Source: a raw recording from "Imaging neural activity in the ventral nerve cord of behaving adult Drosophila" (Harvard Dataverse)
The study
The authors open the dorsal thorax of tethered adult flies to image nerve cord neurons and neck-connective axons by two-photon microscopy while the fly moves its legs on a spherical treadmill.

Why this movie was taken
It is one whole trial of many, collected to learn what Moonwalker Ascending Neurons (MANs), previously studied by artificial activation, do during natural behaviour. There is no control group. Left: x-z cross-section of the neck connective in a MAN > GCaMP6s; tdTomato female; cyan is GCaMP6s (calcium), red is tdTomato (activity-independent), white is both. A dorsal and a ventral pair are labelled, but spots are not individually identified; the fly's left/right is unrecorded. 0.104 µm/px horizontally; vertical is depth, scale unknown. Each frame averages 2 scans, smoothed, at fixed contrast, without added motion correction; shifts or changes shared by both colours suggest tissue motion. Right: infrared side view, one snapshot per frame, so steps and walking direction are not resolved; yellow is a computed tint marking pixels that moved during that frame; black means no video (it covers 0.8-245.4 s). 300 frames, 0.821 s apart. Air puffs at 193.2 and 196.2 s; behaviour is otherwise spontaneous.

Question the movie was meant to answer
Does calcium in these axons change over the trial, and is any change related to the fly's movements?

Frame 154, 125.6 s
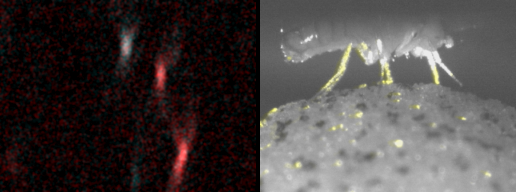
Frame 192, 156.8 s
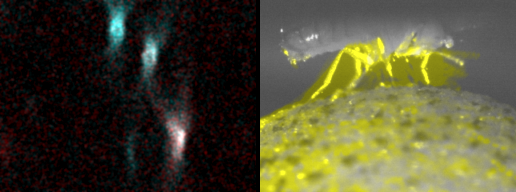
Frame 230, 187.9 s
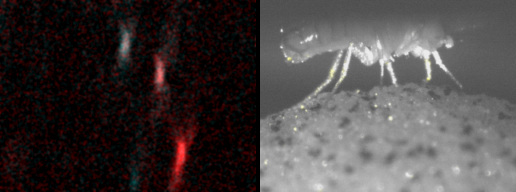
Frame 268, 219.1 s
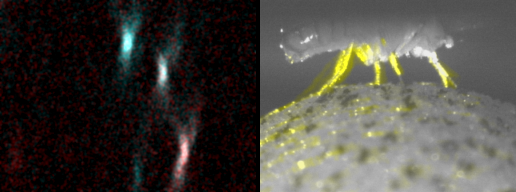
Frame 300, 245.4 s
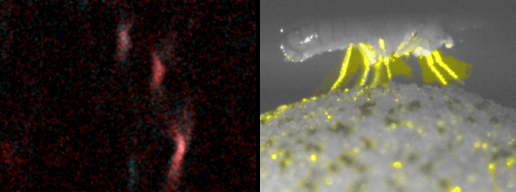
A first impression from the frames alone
Among moving frames, the shallow pair looks brightest when the ball moves modestly and weaker when the ball is moving most. Seen in the sampled frames: the most strongly and uniformly moving ball (0.8, 14.0, 27.9, 202.7, 210.1 s, with 48.4 and 91.1 s intermediate) goes with low or middling calcium in the shallow pair, whereas some of its brightest frames (34.5, 156.8, 216.7, 219.1, 230.6 s) have patchy ball motion with legs moving but mostly near the ball. 83.7 and 119.0 s are partial exceptions. The notes link calcium to whole-body movement, but not to an inverse relation within movement. Inference: these axons may report effort against the substrate, such as pushing, braking, slow backward steps or struggling, rather than speed. Several low-calcium frames are early in bouts, so time since onset is a serious confound; 202.7 and 210.1 s are not early, and carry most of the weight. The tint measures changed pixels, not velocity.

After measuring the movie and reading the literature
Nerve cells signal pushing more than steady walking
In this recording two nerve fibres are not reliably brighter when the ball moves less, although in both recordings of one other fly they are, which fits a published result that these cells report pushing on the ball more than walking forward.

The decisive test could not be run: the files hold no ball velocity, and pushing force was not measurable. And in the movie where the idea arose, the measurement available went against it.

Moonwalker Ascending Neurons carry information from the nerve cord to the brain. The first reader suspected that, within movement, the shallow pair is brightest when the ball moves little, and inferred effort against the ball rather than speed.

The named frames are described correctly, but they do not represent the movie. Over 155 moving frames the rank correlation is -0.02. With indicator decay and bout time handled it is -0.07, p 0.37; with red signal and tissue shift also controlled, late in bouts, +0.06. Only 5 of 9 testable bouts have the stated sign. Results leaning the reader's way are a negative relation one frame later (-0.17), offset by a positive one at the same frame (+0.14), and low drive in running after the air puffs (36 frames). Calcium takes about five frames to build, and three of the five low frames are at bout onset.

The relation does occur in both trials of fly 4: differences -0.171 and -0.243 with intervals excluding zero, in 7 of 8 and 5 of 5 bouts, in each axon, and almost unchanged after controlling for red and tissue shift. In the earlier trial it is confined to the first half. Fly 1 is mixed: significant by rank test, not by bout bootstrap. So it is clear in one of three animals.

Why is inference. Frames picked for extreme values in fly 4 often show a tall, bent-leg stance when the axons are bright and the ball nearly still, and a uniformly moving ball when they are dim, with exceptions. The source paper ties dMAN events to pushing down with all six legs. Chen 2023 reports stronger encoding of pushing and backward walking than of forward walking in MANs, and says that walking often co-occurs with pushing. Such a preference would give an inverse relation in some trials and not others, without any graded speed code.

Could processing create it? Each frame averages two scans and the tint saturates, so fast motion smears axons and speed is poorly resolved. The smear controls argue against this as the source in fly 4, but the tint could conceal or distort a relation in the main movie. The excerpt itself mattered: the first reader saw sampled frames, and the full series did not bear them out.

Verdict: frames confirmed, relation not established in this movie, interpretation partly supported and largely already published.

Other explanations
1) Indicator lag and bout onset: probably the largest cause of the first reader's pattern in THIS movie (about 60%); three of five low frames are at onset and calcium needs about five frames to build. It does not explain frames 248 and 257, nor fly 4.
2) Puff-evoked running differs from spontaneous bouts: frames 248 and 257 follow the puffs; drive rho -0.29 after against -0.02 before, n=36. Possible in the main movie, about 25%, underpowered; the three other movies show no puffs, so puffs are not needed for the relation there.
3) Tissue motion, smear or registration: about 7%. In 1621 red falls with ball tint (-0.19), and 18 of the scored frames in 1613 and 6 in 1621 sit at my registration limit. But controlling for red and shift barely changes fly 4 (-0.30 to -0.29; -0.46 to -0.44).
4) The cells brake or suppress forward walking: allowed by the correlation and by a published simulation, untested here; about 15%.
5) The tint is a poor speed measure: it saturates and counts changed pixels. It could hide a true relation in the main movie, and part of the fly 4 relation may be steady against intermittent motion, not speed.

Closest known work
PMC10076225 (nearest; passages opened; Chen et al. 2023): MANs show prominent encoding of pushing and backward walking and weaker encoding of forward walking, which often co-occurs with pushing. Same: the preference that would produce an inverse relation. Different: classified behaviours, not amount of ball motion. Left as new: only the crude inverse relation with ball tint in one fly, which their result would predict.
PMC6197219 (source, opened): dMAN events with push-down; no within-movement speed relation in the text read.
PMC11446846 (passages opened): describes MAN as assisting backward walking by inhibiting forward walking, and simulates MAN suppressing walking-promotion neurons; no MAN recording in those passages.
PMC7710706 (search listing only): MDN targets; different cells.

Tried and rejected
Ball height as a proxy for pushing: rejected as unreliable, because its SD at rest was 4.6-5.4 px in three of four movies; its correlation with drive was weakly positive in all four (0.10 to 0.30), which I do not count as evidence. Snapshot sharpness as speed: computed, not used. Saturated-tint fraction: same conclusions as mean tint. Decay fitted to rest failed in fly 1 (no rest pairs), so fixed constants were used. Steady-against-intermittent split in the main movie: only 6 steady late frames. Opposite deep-pair relation: inconsistent. Signed ball velocity, the test the first reader asked for, cannot be run: one snapshot per 0.7-0.8 s.

